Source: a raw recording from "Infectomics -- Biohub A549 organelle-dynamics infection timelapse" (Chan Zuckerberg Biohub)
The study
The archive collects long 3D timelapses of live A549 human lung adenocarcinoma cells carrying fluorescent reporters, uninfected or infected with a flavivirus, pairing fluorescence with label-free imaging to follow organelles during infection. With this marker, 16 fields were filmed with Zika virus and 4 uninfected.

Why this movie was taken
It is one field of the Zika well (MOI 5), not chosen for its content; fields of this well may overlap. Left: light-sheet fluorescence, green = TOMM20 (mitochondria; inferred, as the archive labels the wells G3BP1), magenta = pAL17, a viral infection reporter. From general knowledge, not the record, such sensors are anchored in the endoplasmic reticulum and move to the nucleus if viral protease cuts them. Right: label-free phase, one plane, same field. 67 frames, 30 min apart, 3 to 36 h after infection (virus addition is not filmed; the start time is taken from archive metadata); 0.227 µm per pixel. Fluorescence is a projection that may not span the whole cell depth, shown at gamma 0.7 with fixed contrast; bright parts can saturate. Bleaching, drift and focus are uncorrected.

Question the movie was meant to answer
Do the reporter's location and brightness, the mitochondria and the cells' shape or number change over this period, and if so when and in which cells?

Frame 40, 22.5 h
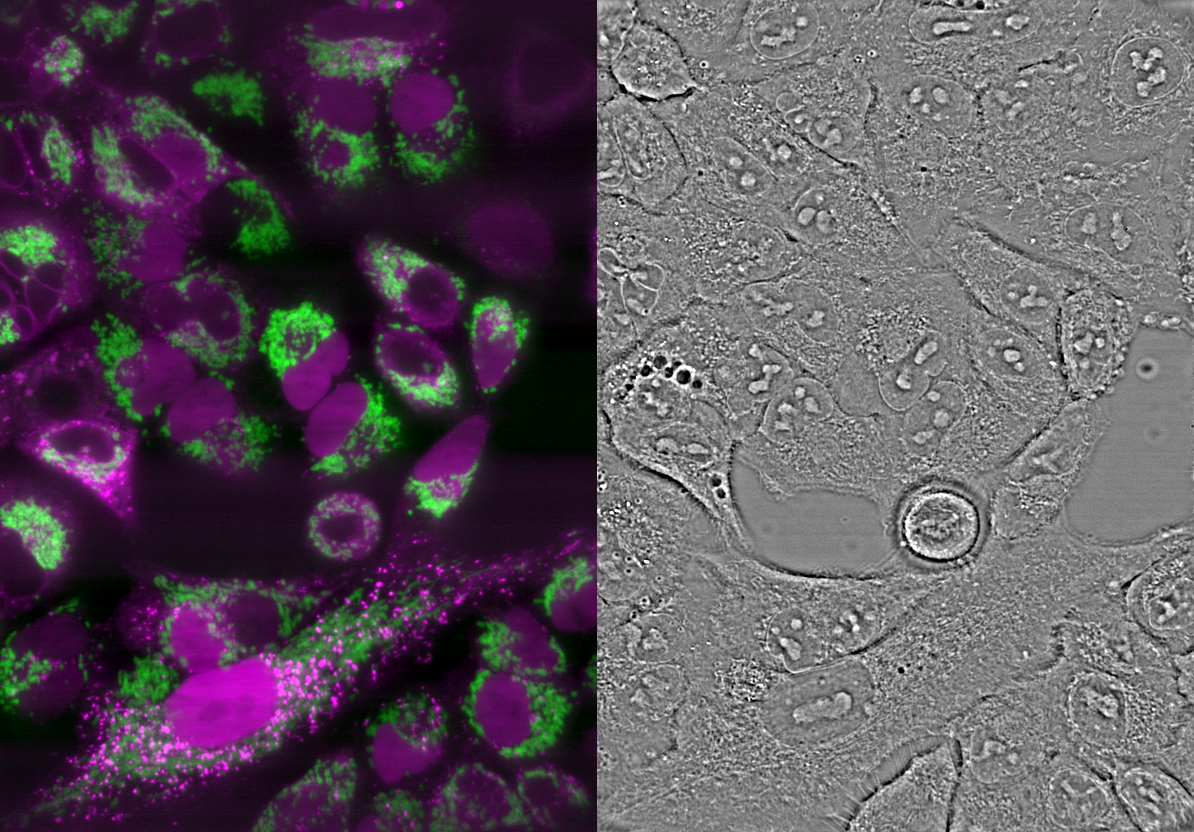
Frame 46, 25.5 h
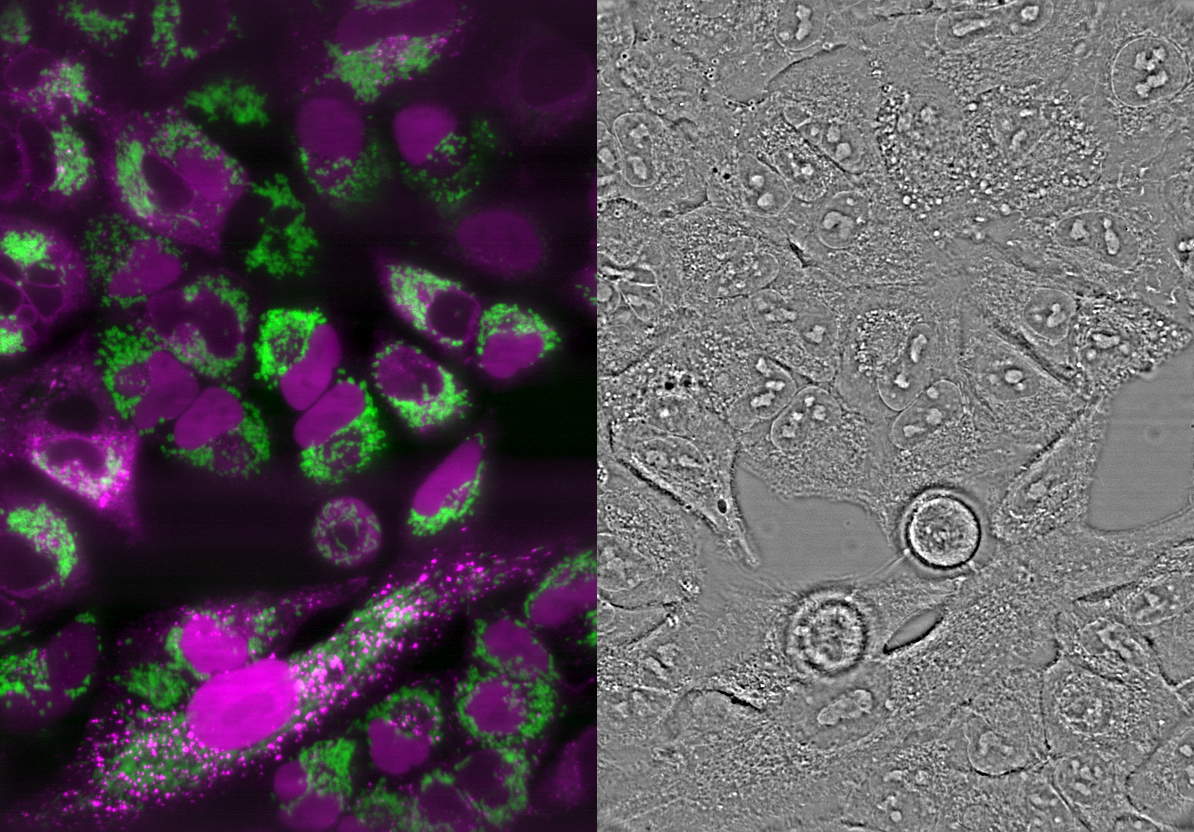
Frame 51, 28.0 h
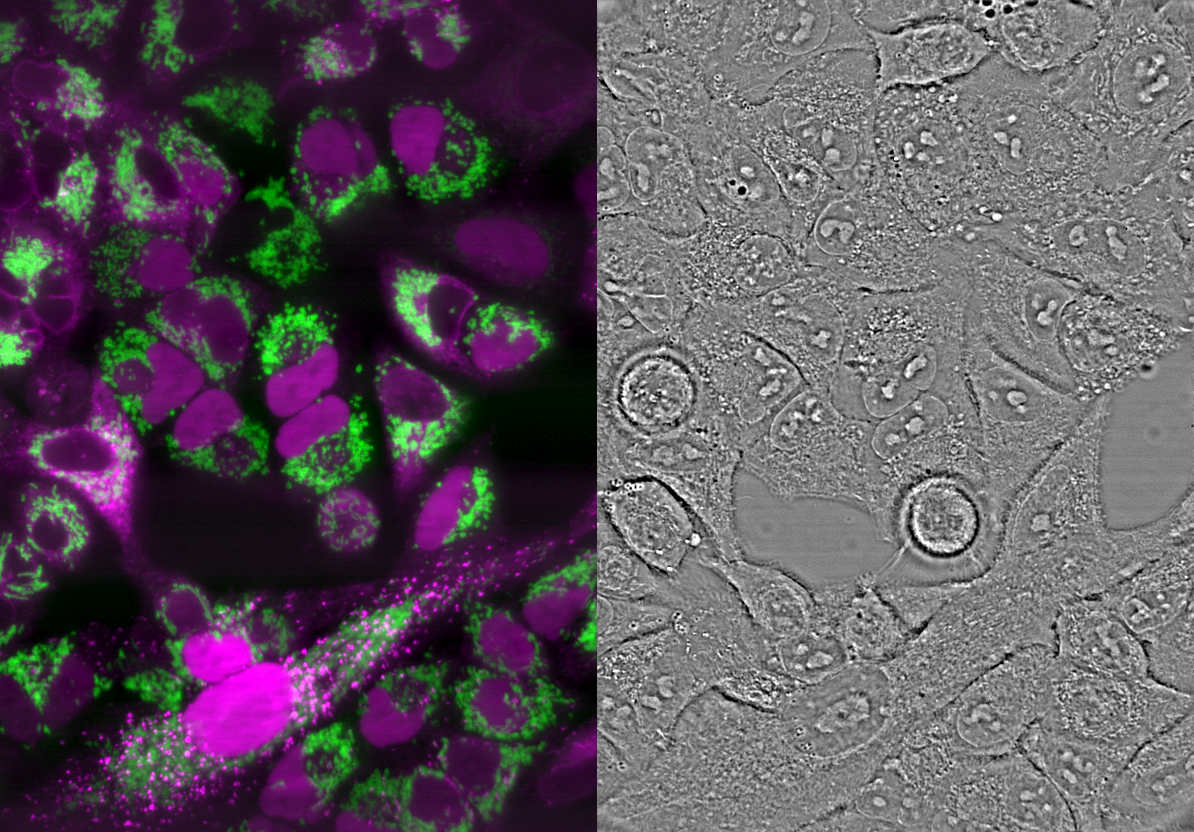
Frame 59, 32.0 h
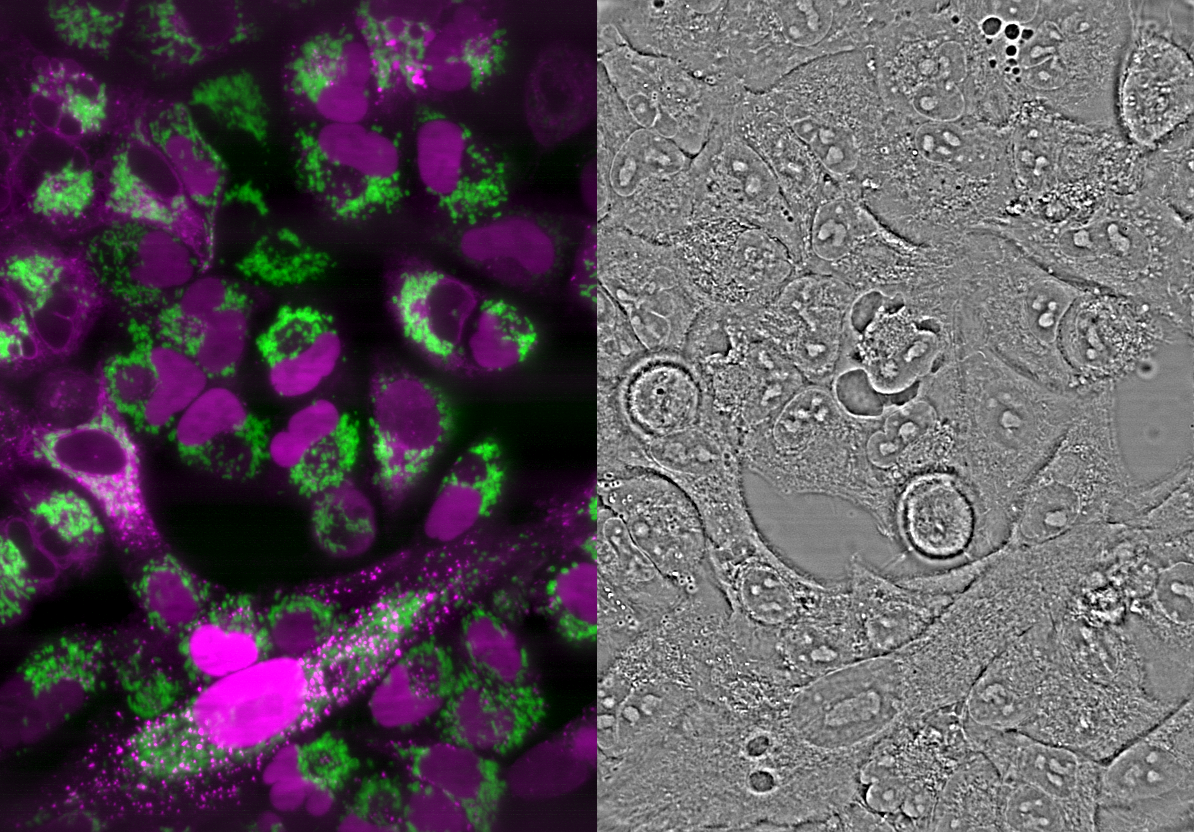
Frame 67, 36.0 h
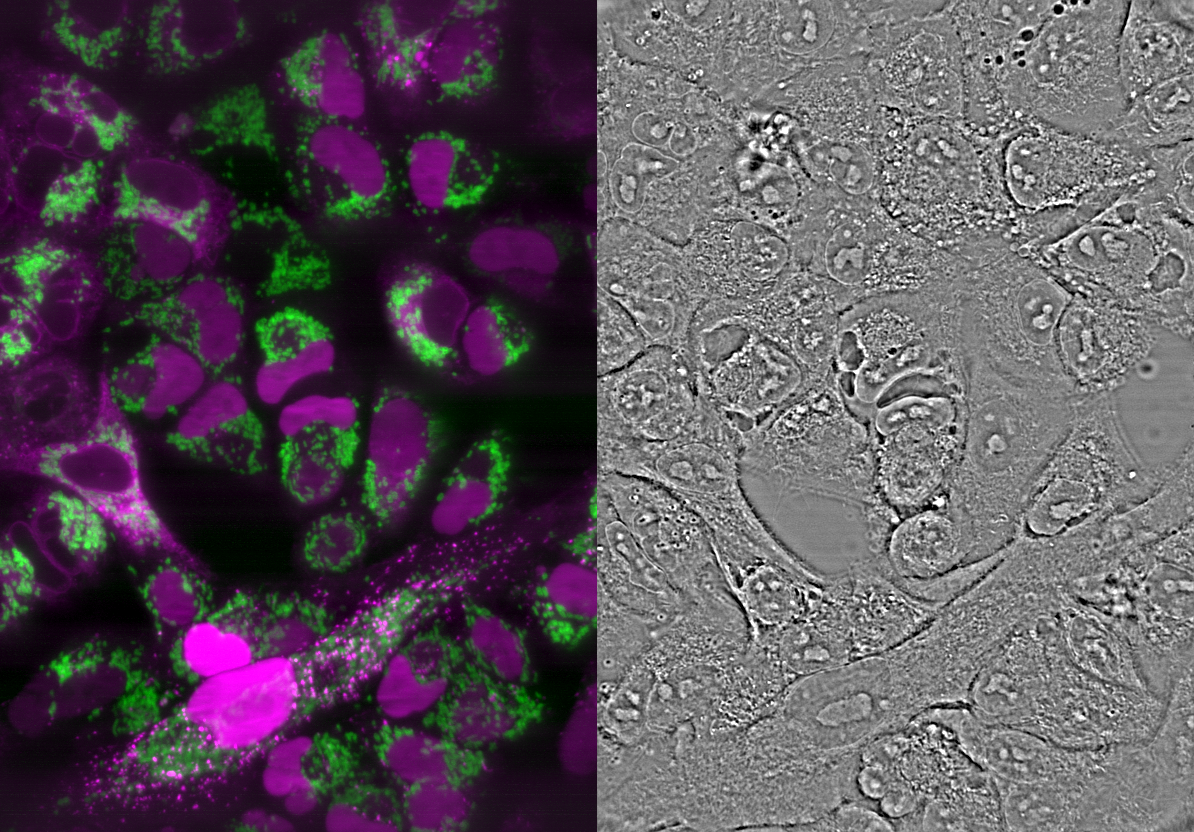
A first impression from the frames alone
Possible entosis: a newborn cell may be entering a neighbour with a filled nucleus. After the long-rounded cell splits at 33.0 h, compact bodies stack against the lower central cell. By 35-36 h a round profile with its own rim and mitochondria lies within that cell's mitochondrial zone, and the cell's filled nucleus becomes a crescent. In other work, mitotic rounding and de-adhesion can drive entosis, and a crescent host nucleus is a classic sign of it. Simple overlap in the projection is at least as likely, because the host nucleus was already lobed at 32 h and the upper cell's nucleus bends without a visitor. If real, delayed mitosis would be leading to cell-in-cell invasion during infection. The profile and crescent are seen; internalisation is a guess.

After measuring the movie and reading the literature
Crescent nucleus probably not a swallowed newborn cell
In one Zika-exposed cell, a round body that seemed to be a newborn neighbour crawling in is more likely the cell's own compartment beside its nucleus, present before the neighbour divided, although the newborn does overlap the cell and depth could not be tested.

Whether one cell encloses another is a question of depth, and this film is a projection; that test could not be run. What follows is a best reading of one event.

The division is real. A cell below the central pair rounds at about 19-20 h, stays round until 32.5 h, and becomes two bodies at 33.0 h. The upper body overlaps the lower central cell. That cell's nucleus grows more concave: solidity falls from 0.92-0.96 (frames 44-59) to 0.83, and its notch from at most 6.7 to 11.7 px at 36 h.

The "round profile" proves to be two objects. A granular disc sits in the notch; 7-9 µm below it a second nucleus, probably the daughter's, comes into focus from 35 h. On the notch side, a reporter patch and granular zone are visible from 23.5-25.5 h, long before the split. In an equal-distance control the notch-side sector was brightest in 14 of 16 frames and its neighbour in the other 2, so nuclear glare is not the cause. A lopsided cytoplasm could also give this; roundness rests on the images.

Similar notched nuclei beside a mitochondria-bordered zone, with no visitor, occur in about 8 cells across 4 of 4 infected fields, counted by eye and possibly overlapping. None was clear in 2 of 2 uninfected fields, but some bent nuclei occur there and they lack reporter filling. In SNB19 cells Zika forms a compact compartment beside a concave, bean-shaped nucleus (PMC8699624); one-sided clustering is reported in A549 (PMC13288479). That our disc is this compartment is inference.

Several measurements go against this reading. The notch exceeds its earlier range only at 35-36 h, as the second nucleus comes into focus, while the upper twin's notch hardly changes (6.4 to 7.2 px). So squeezing by the settling daughter may contribute. The second nucleus is brighter than its supposed sister, and the mitochondria on its left are intermediate between host and sister; only its lower rim is sister-like. The mitochondrial totals show no gain in the host zone at the split but are noisy.

Projection of a newborn cell lying over its neighbour could by itself produce the appearance of internalisation. I see no entotic vacuole of the kind reported in adherent cells (PMC5624876), but a single phase plane may miss one. The film stops at 36 h.

Verdict: overlap and crescent confirmed in 1 event; entry not supported and not excluded (6%). The crescent is most likely a known feature of Zika-infected cells, perhaps deepened by crowding. The archive's 3D stack at 33-36 h would decide.

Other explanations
1. Early entosis of the daughter (about 6%). For: round body after long rounding, late deepening of the crescent, possible host mitochondria on its left side. Against: the patch precedes the split; the incoming nucleus is 7-9 µm from the notch; no visible entotic vacuole; sister-like lower rim; similar crescents without visitors.
2. The second nucleus is another cell's or the host's own (about 8%). For: reporter 0.171 against 0.118 in the sister; nothing of the upper daughter in focus by fluorescence at 33-34.5 h. Against: its body is followed in phase.
3. Other or unresolved arrangement (about 6%).
Compatible contributors, not part of that sum: outside squeezing by the settling daughter causes the final deepening (about 40%; timing fits, a check, but the disc lies between the two nuclei); the compartment is an ordinary centrosome/Golgi zone or an aggresome (about 30%; compact juxtanuclear mitochondria also occur in uninfected fields).
Frame splice or display artefact: unlikely (consecutive frames move smoothly).

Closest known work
Nearest: PMC8699624 (opened, passages): Zika in SNB19 cells forms one compact, mostly toroidal viroplasm around the centrosome (mature in 79% of infected cells at 24 h), with the nucleus typically concave and bean-like. Same: form, place, timing. Differs: cell line, direct ER and viral markers. Left as new: nothing established; only a live view in A549, with the compartment unidentified.
PMC13288479 (opened, passages): Zika and West Nile replication vesicles cluster on one side of the nucleus in A549; mitochondria condense there in West Nile infection by 30 h. Fixed cells.
PMC10754076 (opened, passages): perinuclear main replication compartments of 50-300 µm², live imaging.
PMC13517270 (opened, passages): Zika compartment around the centrosome; NS3-driven version.
PMC5915449 (opened, passages): perinuclear Zika factories in Vero cells.
PMC5505699 (opened, passages): mitosis can drive entosis; no virus.
PMC5624876 (opened, passages): entosis in adherent cells, with large vacuole and crescent outer nucleus.
PMC9640912 (title and opening only): protease-cleaved dengue reporter.

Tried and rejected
Automatic counting of concave filled nuclei: threshold also caught bright cytoplasm, discarded. First nucleus tracker merged the two nuclei; replaced by seeded watershed. Disc/surround ratio was confounded by distance from the nucleus and mis-hit at frame 65; replaced by an equal-distance sector control. Reporter level as a lineage test did not match the sister and is counted against the reading. In a check the automatic gap was misplaced at frame 56 and the totals are noisy. Not possible here: optical sections, membrane or viral labels, later frames, blinded counts.

